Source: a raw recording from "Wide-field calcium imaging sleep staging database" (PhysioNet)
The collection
GCaMP recordings of 12 mice at 16.81 Hz, scored by the authors in 10 s epochs as wake, NREM sleep, REM sleep or artefact, as a database for sleep staging. This is one recording of many. The minute was picked to hold a change of state if there was one, not for what it shows, so it may be uneventful.
What is filmed: live widefield GCaMP calcium imaging of the whole dorsal cortex in a single view, front apparently up; single cells are not resolved. The authors scored the first three 10 s epochs as NREM sleep and the last three as REM sleep. No stimulus is mentioned; the exact genotype is not given. Grey shows signal change: mid-grey is baseline, white +2.0%, black -2.0%; outside the brain is black. One contrast is used throughout, set for this movie alone. The 504 frames cover 0 to 60 s (about 0.12 s apart), each the mean of 2 and enlarged 4-fold. Scale is not recorded. The whole-brain mean appears to have been removed, so shared slow waves are hidden and regions can look opposed.

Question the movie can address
How does the spatial pattern of cortical calcium signal vary over this minute, and does it differ between the scored states?

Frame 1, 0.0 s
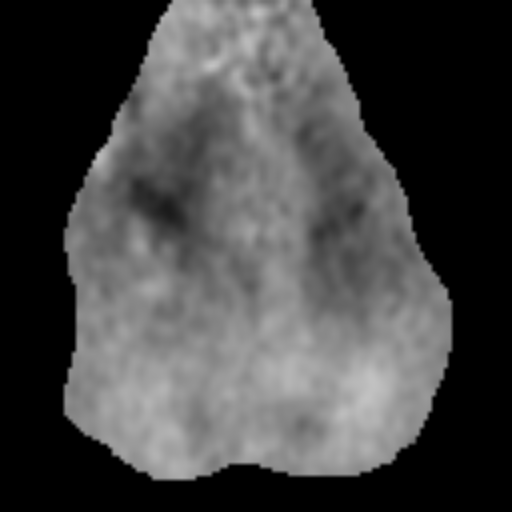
The dorsal cortex of a sleeping mouse fills the view, with frontal and motor areas toward the front, somatosensory cortex along the flanks, retrosplenial cortex by the midline and visual cortex at the back. Neurons that fire admit calcium, which brightens GCaMP, so each patch reports the pooled activity of many cells and their processes, smoothed by the sensor's slow decay. In NREM sleep generally, cortical and thalamic neurons alternate between joint firing and joint silence, and these slow waves sweep across areas. In REM sleep, cholinergic drive largely replaces that rhythm with a more desynchronised, region-specific pattern. This minute spans a scored switch from NREM to REM, so it can ask whether the regional pattern changes with state.

The cortex is now scored as NREM. Motor and somatosensory territories in both hemispheres lie below the brain-wide average, most deeply in a compact patch on each side, while posterior, probably visual, cortex sits slightly above it. The rough mirror symmetry fits callosal and shared thalamic coupling of matching areas. Those sensorimotor neurons may be in a local down state, but because the mean was removed, they may simply be less active than the rest, and one frame cannot show a wave.

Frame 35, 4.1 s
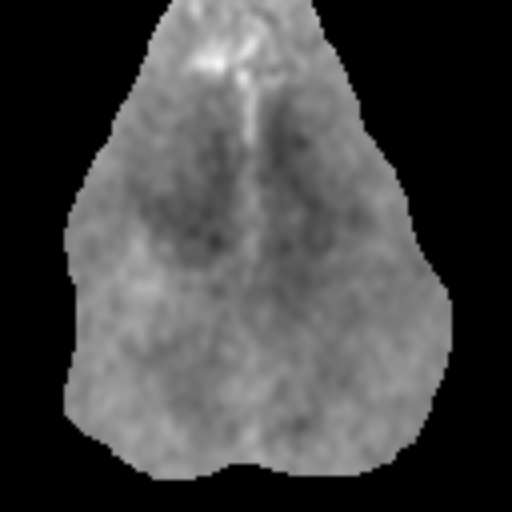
Motor and medial sensorimotor cortex keep returning to below-average activity, but the depth and extent change within a second. The low signal deepens in both hemispheres at 0.7 s while retrosplenial and other posterior cortex rises relative to it. By 1.3 s that front-back contrast has largely faded. At 2.0 s the low signal is stronger on one side, and by 4.1 s it again flanks the midline in both hemispheres. In NREM, slow waves that reach areas at different times could leave such shifting differences, but these samples do not show a travelling front, and the shared wave has been removed.

The thin bright midline and its frontal branches probably mark the sagittal sinus and its tributaries, where blood and mean removal can give contrast without local firing. A narrow oblique line, clearest at 2.0 s, runs through the compact patch I called most deeply suppressed; a vessel or skull suture may contribute there, so that patch is weak evidence for a local down state.

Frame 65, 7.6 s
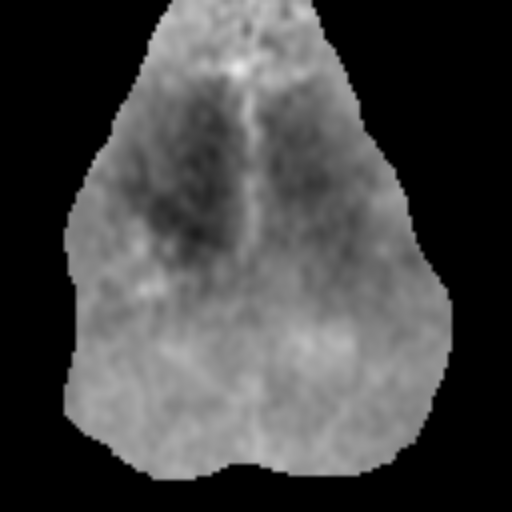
Motor and sensorimotor cortex leaves its low state and then falls into a deeper one, so its relative suppression in NREM comes in episodes rather than being fixed. By 5.8 s the low signal has shrunk to a strip beside the midline, and motor cortex in one hemisphere sits slightly above the brain-wide average. At 7.0 s an oblique low band crosses medial somatosensory cortex on both sides, reaching toward parietal cortex on one. By 7.6 s the deepest low lies farther forward, across both motor areas but unequally, while parietal cortex is raised. A down state spreading forward could do this, but so could separate regional dips.

The low now extends well beyond the oblique line, making local neuronal silence more plausible than I allowed. The sinus stands out again as motor cortex falls and was faint at 5.8 s. With little neuronal signal of its own, it may look bright because a shared dip was subtracted.

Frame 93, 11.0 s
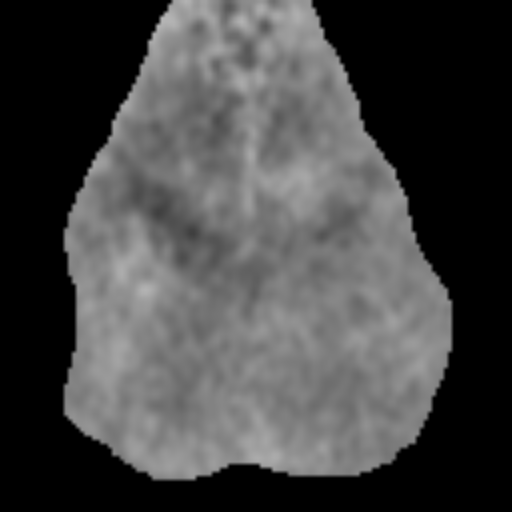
Sensorimotor cortex goes through another NREM episode in which relative suppression changes place within half a second, lifts, briefly returns and then fades. At 8.7 s the deepest low sits in medial somatosensory to parietal cortex of the hemisphere whose motor area was less suppressed at 7.6 s. By 9.3 s that patch has largely recovered, and both motor areas are low together. A local down state, with neurons silent in one hemisphere, fits so brief and lopsided a dip, and callosal coupling could explain the return to symmetry. A wave reaching the hemispheres at different times would also fit, but no travelling front is resolved. The motor low eases at 9.5 s, deepens again in both hemispheres at about 10.3 s, and by 11.0 s motor cortex is near the brain-wide average.

At 8.2 s, thin oblique lines converge on a midline stem, resembling the coronal and sagittal sutures at bregma, though vessels are possible. The oblique band I described at 7.0 s is therefore doubtful as neural activity; the broad patch at 8.7 s follows no such line.

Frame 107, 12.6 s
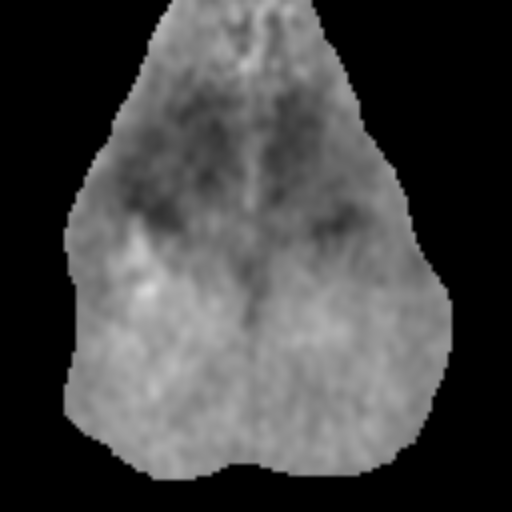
Motor cortex falls into another bout of relative suppression, starting unevenly and ending in both hemispheres, within NREM. At 11.6 s both motor areas are moderately low; by 11.8 s the low fills motor and sensorimotor cortex of one hemisphere while the other is near average. It then narrows toward the midline, and by 12.6 s both motor areas are deeply low, with parietal and posterior cortex raised. Local down states joined through callosal or thalamic coupling could produce this sequence, but the hemispheres do not lag in a simple order.

A small patch of lateral somatosensory cortex, perhaps barrel cortex, stays raised in one hemisphere from 11.2 s while motor activity swings. Sustained local firing is possible, but its fixed edge against the oblique low band also suggests a vessel or suture.

The midline now looks bright between low motor areas yet dark between raised posterior areas, so mean subtraction alone, my earlier explanation, cannot account for its contrast.

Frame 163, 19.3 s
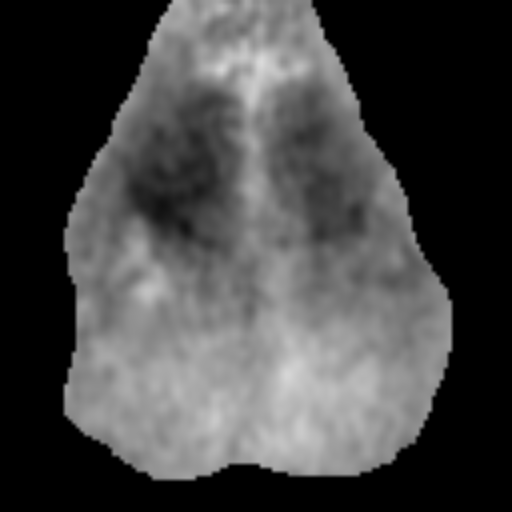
Motor and sensorimotor cortex passes from patchy, lopsided suppression into a deep low in both hemispheres, still within NREM, with one burst of posterior firing on the way. At about 13.8 s the low lifts from much of motor cortex and lies mainly in parietal cortex. By 16.0 s the hemisphere opposite the raised lateral patch holds the low parietal area, which then reverses: at 17.1 s retrosplenial cortex there brightens to about +0.9%, parietal and more lateral cortex follow roughly a tenth of a second later, and all are back near average by 17.5 s. Retrosplenial connections could carry this spread, though staggered thalamic input could too. Both motor areas are low throughout and deepen by 19.3 s, while retrosplenial and visual cortex rises, more in that opposite hemisphere.

This front-back split could be an early shift toward REM, or another NREM episode: other mouse imaging finds occipital activation dominant in REM, yet NREM itself repeatedly passes through REM-like and opposite patterns [PMC9653484]. Falling motor activity alone would also lift posterior cortex relative to the mean.

The raised lateral patch has now persisted through all these swings, so a vessel or optical source is likelier than the barrel-cortex firing I suggested.

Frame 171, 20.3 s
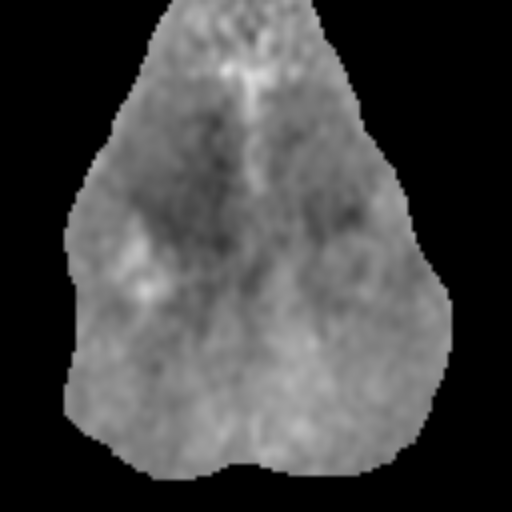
Motor and sensorimotor cortex comes out of its deep low over about a second, so the front-back split at 19.3 s did not begin a lasting shift toward REM. It fits the transient REM-like patterns that other mouse imaging finds alternating with opposite ones during NREM [PMC9653484]. The recovery is uneven: by 20.3 s motor cortex opposite the raised lateral patch is near the brain-wide average, while the other hemisphere's motor and medial sensorimotor cortex stays moderately low. Posterior cortex loses its relative excess as motor cortex rises, which mean removal alone could produce.

During the recovery, medial somatosensory to parietal cortex dips at 19.4 s, recovers by 19.7 s and dips again about as deeply at 19.9 s, mainly opposite the patch. Local populations dropping in and out of firing at a delta-like pace could do this, but two dips do not establish a rhythm.

As the motor low fades, narrow oblique bands remain in mirrored positions, clearest at 20.2 s, which supports sutures or vessels there.

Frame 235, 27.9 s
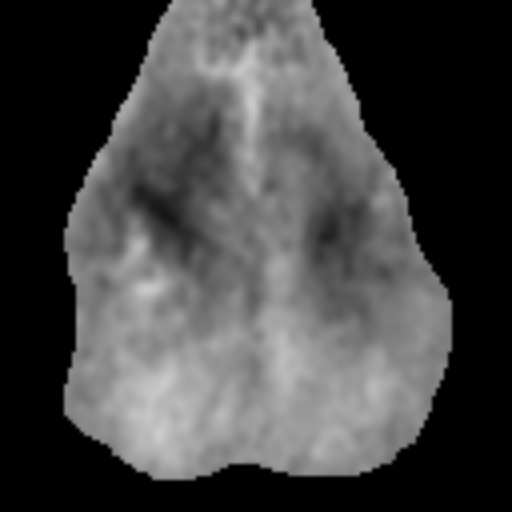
Sensorimotor cortex passes through two more bouts of relative suppression separated by near-average activity, still in scored NREM, but the low now lies farther back than before. Parietal cortex opposite the raised lateral patch falls first, by 21.3 s, and motor cortex joins it briefly at 21.6 s. Activity is nearer average by 24.1 s. At 25.4 s the returning low is strongest in the hemisphere with the patch; by 26.6 s it is deep in somatosensory cortex on both sides, at about -1%, and in parietal cortex opposite the patch, while motor cortex is only mildly low. The populations silenced together therefore differ from those at 19.3 s, as separate slow waves with different origins would produce.

Medial motor cortex seems to leave each low before lateral sensorimotor cortex. At 22.8 s a raised area beside the midline, mainly opposite the patch, is too broad for the sinus alone, so local firing there is plausible. At 27.9 s the lows sit more laterally while medial cortex is near average and visual cortex is raised, most on the patch side. Medial populations may re-enter an up state first, but samples over a second apart could mix separate slow waves.

The narrow dark oblique line at 27.9 s still matches the suspected suture or vessel.

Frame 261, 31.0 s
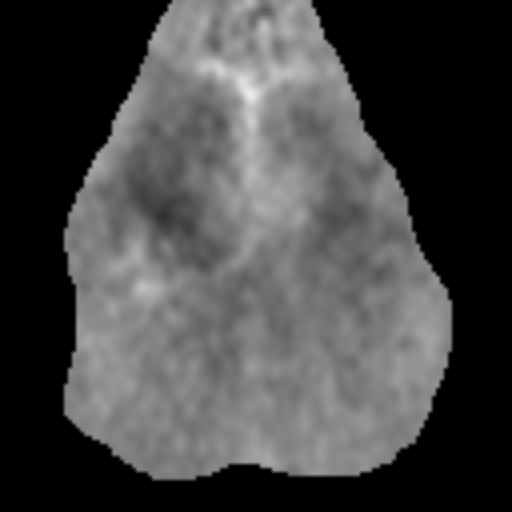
The cortex crosses the scored NREM-to-REM boundary at 30 s without an abrupt change in its regional pattern. Sensorimotor cortex on the side of the raised lateral patch stays below average throughout, weakening at 29.0 s and 31.0 s, while the opposite motor area is less suppressed. The switch may be gradual, and 10 s scoring cannot time it precisely.

Parietal cortex opposite the patch still swings quickly: it is low at 29.5 s, clearly raised at 29.9 s together with adjoining retrosplenial cortex, and low again by 30.5 s. A brief local burst of firing between quieter periods fits this, like an NREM up state, but half-second samples cannot establish a rhythm.

By 31.0 s visual and retrosplenial cortex has lost its relative excess and medial motor cortex opposite the patch is slightly raised. This first second of scored REM therefore shows no posterior activation of the kind I mentioned from other mouse work, and weaker contrast followed earlier NREM lows too.

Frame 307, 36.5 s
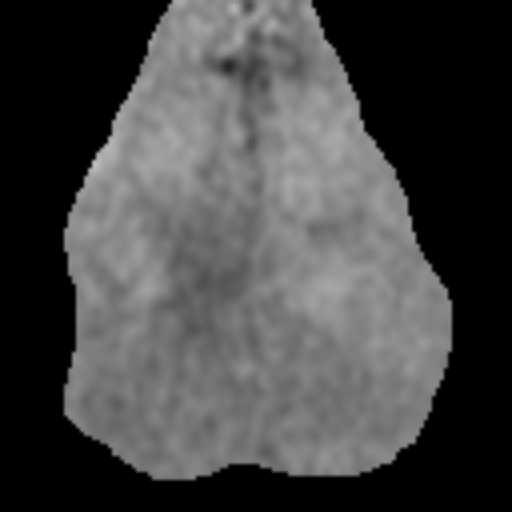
Motor and sensorimotor cortex goes through more relative suppression in scored REM, then leaves it, reversing the front-back pattern. At 32.0 s sensorimotor cortex is deeply low, especially on the raised-patch side, while medial frontal cortex is raised; at 33.8 s the low is mostly confined to motor cortex on the patch side. The contrast fades from 34.7 s, and at 36.5 s both motor areas sit slightly above average, with medial parietal and retrosplenial cortex low on the patch side and visual cortex slightly low. NREM-like down states may outlast the scored boundary before REM-like activity takes over, but one reversed frame could be a passing fluctuation.

The sinus turns from bright to dark by 35.5 s and, with its frontal branches, keeps falling to 36.5 s. Tissue at the lateral edges hardly changes, so a rise in the subtracted shared signal cannot be the main cause. Greater absorption from increased blood volume, which is reported in mouse REM [PMC7758068], fits better.

The lateral patch looks fainter against its surroundings by 36.5 s but keeps its mottled texture, and it lies in the same place in other recordings of this mouse. It is probably a fixed vessel or skull feature whose contrast varies.

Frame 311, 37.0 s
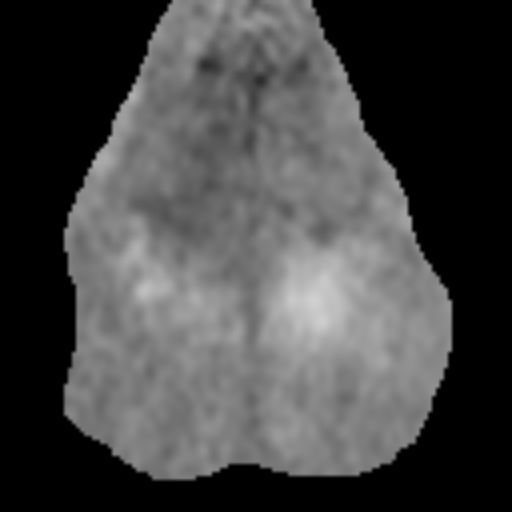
Motor and sensorimotor cortex loses its brief relative excess and falls below average again within scored REM, so the front-back reversal at 36.5 s was a passing fluctuation rather than a settled REM pattern. Motor cortex is still raised at 36.7 s, but both medial motor areas are low by 36.9 s, more so on the patch side. By 37.0 s parietal cortex opposite the patch has brightened sharply, from slightly below average to about +1% within a quarter second, in about the place that rose at 29.9 s, while its mirror site rises only a little. A burst of local firing, entering through thalamic or cortical input, probably drives this, and its recurrence suggests that fast regional swings continue across the scored boundary.

The lateral patch keeps the same outline as its surroundings fall, as a fixed optical feature would.

The frontal sinus and its branches stay dark as motor cortex falls, unlike in earlier lows; a slower increase in blood volume could explain that.

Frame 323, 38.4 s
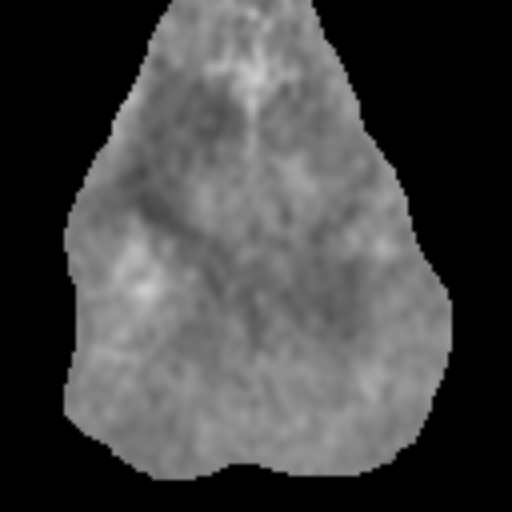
Parietal cortex opposite the lateral patch sends its burst into neighbouring areas within scored REM. By 37.2 s the signal peaks nearer the midline, in probable retrosplenial cortex, and extends back toward visual cortex. By 37.5 s it is weaker but covers most of that posterior hemisphere, and it has largely faded by 37.9 s. Excitatory connections among these areas probably carry the firing, although staggered thalamic input could look the same. The direction is the reverse of the NREM event at 17.1 s, and differs from the retrosplenial-first spread often seen in other mouse REM imaging [PMC9653484], so parietal cortex may start such events itself. The other hemisphere's posterior cortex rises much less, so callosal coupling does not make this event symmetrical.

Parietal cortex brightens weakly again at 38.2 s, then falls below average by 38.4 s, as neurons going quiet after a burst would. A local slow wave persisting into REM fits, but subtracting the mean could exaggerate the dip.

The frontal sinus turns from dark to bright within about a second, ending some three seconds of darkness. That is compatible with a transient rise in blood volume that passes.

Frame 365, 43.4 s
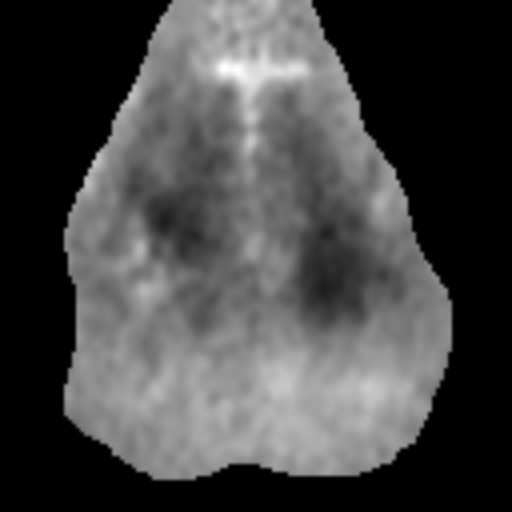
Sensorimotor cortex stays close to the brain-wide average for several seconds of scored REM, then drops into one of its deepest relative lows. From 39.2 s to 41.7 s only motor and somatosensory cortex on the lateral-patch side is mildly low, and motor cortex opposite is slightly raised at 41.7 s. Both motor areas are low by 42.6 s. By 43.4 s the low is deepest in medial somatosensory to parietal cortex opposite the patch, including roughly the area that burst at 37.0 s, and it extends well behind the suspected suture lines, so reduced local firing is likely.

Retrosplenial and visual cortex rises as this low deepens, as in the REM-like pattern known from other mouse imaging [PMC9653484]. Yet NREM produced a similar split at 19.3 s, so a lingering down state remains possible, and subtraction could supply part of the posterior rise. The frontal sinus brightens too, though less than during the NREM low near 22 s; a subtracted brain-wide dip or a fall in local blood volume could contribute.

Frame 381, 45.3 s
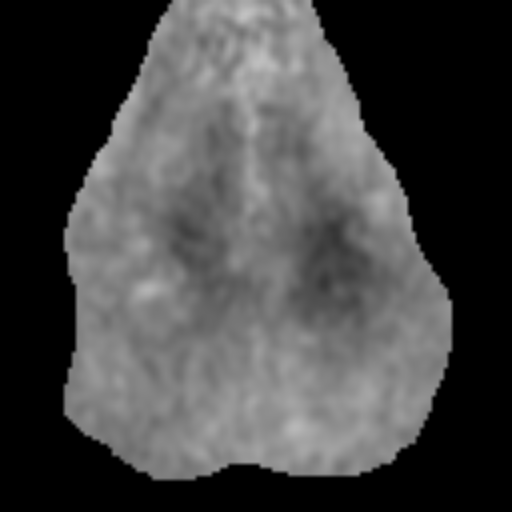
Somatosensory and adjoining parietal cortex holds its relative low for about two seconds in both hemispheres, while motor cortex recovers around it. The low persists on both sides at 43.8 s, and parietal cortex opposite the patch eases and dips again between 44.0 and 44.3 s. Both sides then weaken, but the opposite side remains clearly low at 45.3 s. A single cortical down state usually lasts a few hundred milliseconds, so the lingering down state I suggested at 43.4 s is a poorer fit. Sustained weak firing, or several dips blurred by slow GCaMP decay, is likelier.

The bright sinus fades through 45.0 s, and visual cortex loses most of its relative excess by 45.3 s. Retrosplenial cortex falls less steadily and still averages about half its 43.4 s level. A subtracted brain-wide dip coming to an end could explain part of this, leaving the somatosensory low as the more local change. That persistence may belong to REM, but the shrinking posterior excess gives no sign of sustained REM-like posterior activation.

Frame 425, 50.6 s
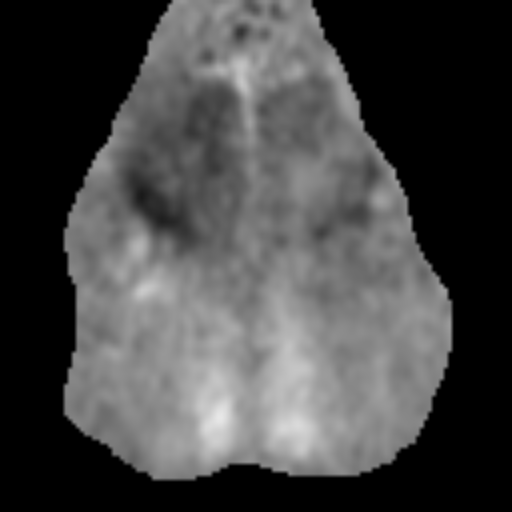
Retrosplenial cortex becomes selectively active on both sides of the midline late in this interval of scored REM. It is modestly raised toward the back at 48.8 s and loses that excess at 49.7 s, when parietal cortex is raised instead and posterior visual cortex dips. From about 50.0 s it then climbs steeply, from roughly +0.3% to +1.0% by 50.6 s, higher than the pair has reached before. Most lateral visual cortex stays near average, so mean removal alone, which would lift all posterior areas equally, cannot explain the two strips. Local firing is likely, and it fits the retrosplenial activation known from other mouse REM imaging, where occipital activity also rises with eye movements and after pontine waves [PMC9653484]; neither is recorded here.

The somatosensory low I described as lasting about two seconds continues, waxing and waning, to 48.8 s, which further weakens the single down-state reading. By 50.6 s parietal cortex has recovered and the low has moved forward into motor cortex, mostly on the lateral-patch side. Its darkest oblique strip follows the suspected suture or vessel, so its depth there may be partly optical.

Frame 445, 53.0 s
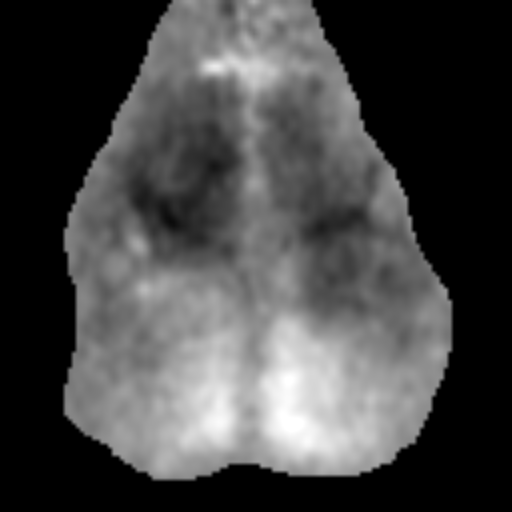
Retrosplenial cortex now holds its activity rather than flickering: the paired strips beside the midline stay raised at every moment for over two seconds of scored REM. They brighten further, from about +1.0% to +1.5%, and by 53.0 s widen into probable medial visual cortex, more strongly opposite the lateral patch. This is the best match so far to the retrosplenial activation that dominates mouse REM in other imaging, although there it often comes as transient events and is stronger in phasic than tonic REM [PMC9653484]. Recurrent excitation and cholinergic or thalamic drive could sustain such firing, but none is measured here.

Somatosensory and parietal cortex opposite the patch behaves differently, falling by 50.9 s, spreading low until 51.8 s, easing at 52.1 s and dipping again by 53.0 s. Retrosplenial cortex stays bright through that easing, so its excess is not simply the subtracted mirror of this dip. Motor cortex on the patch side deepens from 52.1 s, however, so mean removal may still exaggerate the later posterior rise.

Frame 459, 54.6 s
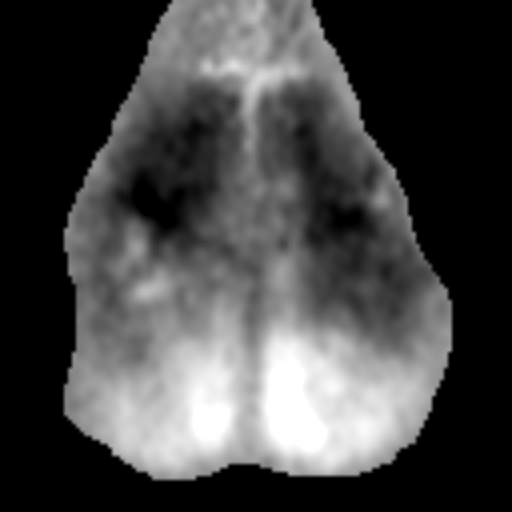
Retrosplenial cortex holds its firing in scored REM, and activity now appears to recruit visual cortex from the midline outward. Retrosplenial cortex opposite the lateral patch intensifies through 53.8 s while lateral visual cortex changes little; from 54.0 s visual cortex brightens in both hemispheres, more widely on that opposite side. Retrosplenial-visual connections could carry this, or shared thalamic drive could reach visual cortex later. It strengthens the match to the posterior activation known from other mouse REM imaging.

Lateral motor and somatosensory cortex falls in both hemispheres meanwhile, so mean removal probably supplies part of the posterior rise. Medial motor cortex instead returns to near average by 54.4 s, across a zone wider than the sinus, so the low is selective. Midline areas may share input that lateral areas lack, although NREM produced a similar medial-lateral split at 27.9 s.

Opposite the patch, the low is now far broader than the oblique line, making reduced firing likelier than an optical cause there.

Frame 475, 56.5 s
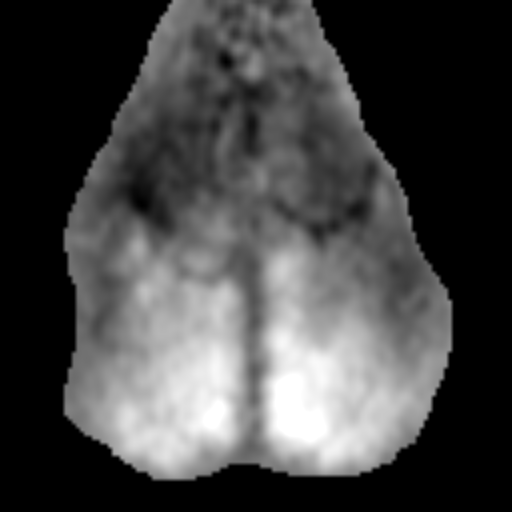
Retrosplenial and visual cortex stays active for another two seconds of scored REM, and the raised territory extends forward into parietal cortex on both sides. Opposite the lateral patch, parietal cortex eases, dips briefly at 55.2 s, then recovers. The raised strip beside the midline reaches forward by 55.6 s and widens outward by 56.2 s, before its lateral part weakens slightly. Retrosplenial connections could recruit parietal neurons in this order, though release from local suppression or shared thalamic drive could too. Broadening is the clearer change, because much of the retrosplenial core opposite the patch sits at the display limit and its peak cannot be followed.

Motor cortex stays low but eases by 56.5 s while the parietal rise largely persists, so that rise is not just the subtracted mirror of a deepening motor low.

The frontal sinus falls by nearly 2% over the same two seconds and turns from bright to dark. The lateral edges barely change, so the subtracted mean cannot explain it; increased blood volume following the widespread firing is likelier, and mouse REM is known to raise blood volume [PMC7758068]. Incompletely corrected absorption could then shape the signal near large vessels.

As the broad low recedes opposite the patch, a thin curved dark line remains, probably a suture or vessel. It may also sharpen the front edge of the parietal rise.

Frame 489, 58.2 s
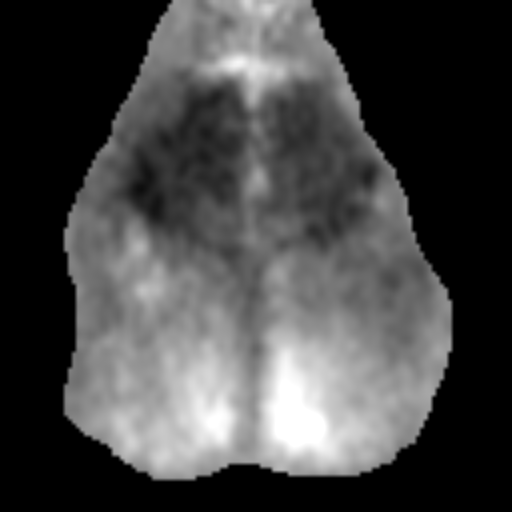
Retrosplenial and medial visual cortex keeps firing in scored REM while the surrounding recruited areas drop out, so the broadening I described at 56.5 s was temporary. Parietal cortex fades first on the lateral-patch side, soon after 56.5 s, then opposite it from 57.4 s. Lateral visual cortex holds until about 57.7 s and then weakens in both hemispheres, leaving by 58.2 s a bright retrosplenial core that is stronger opposite the patch. Local recurrent or thalamic drive may sustain this core, while its neighbours fire only when input is strong enough to spread.

Medial motor cortex opposite the patch is briefly near or slightly above average at 57.1 s, then both motor areas fall together. Since posterior activity shrinks meanwhile, mean removal against a growing posterior rise cannot explain this, and reduced motor firing is likelier.

The sinus recovers from its darkest point, about -1.7% near 56.7 s, to near background by 58.2 s as its frontal branches brighten and the curved line fades. An excursion of about three seconds, largely confined to the vessels, looks more like a passing blood-volume change than neuronal firing or mean subtraction.

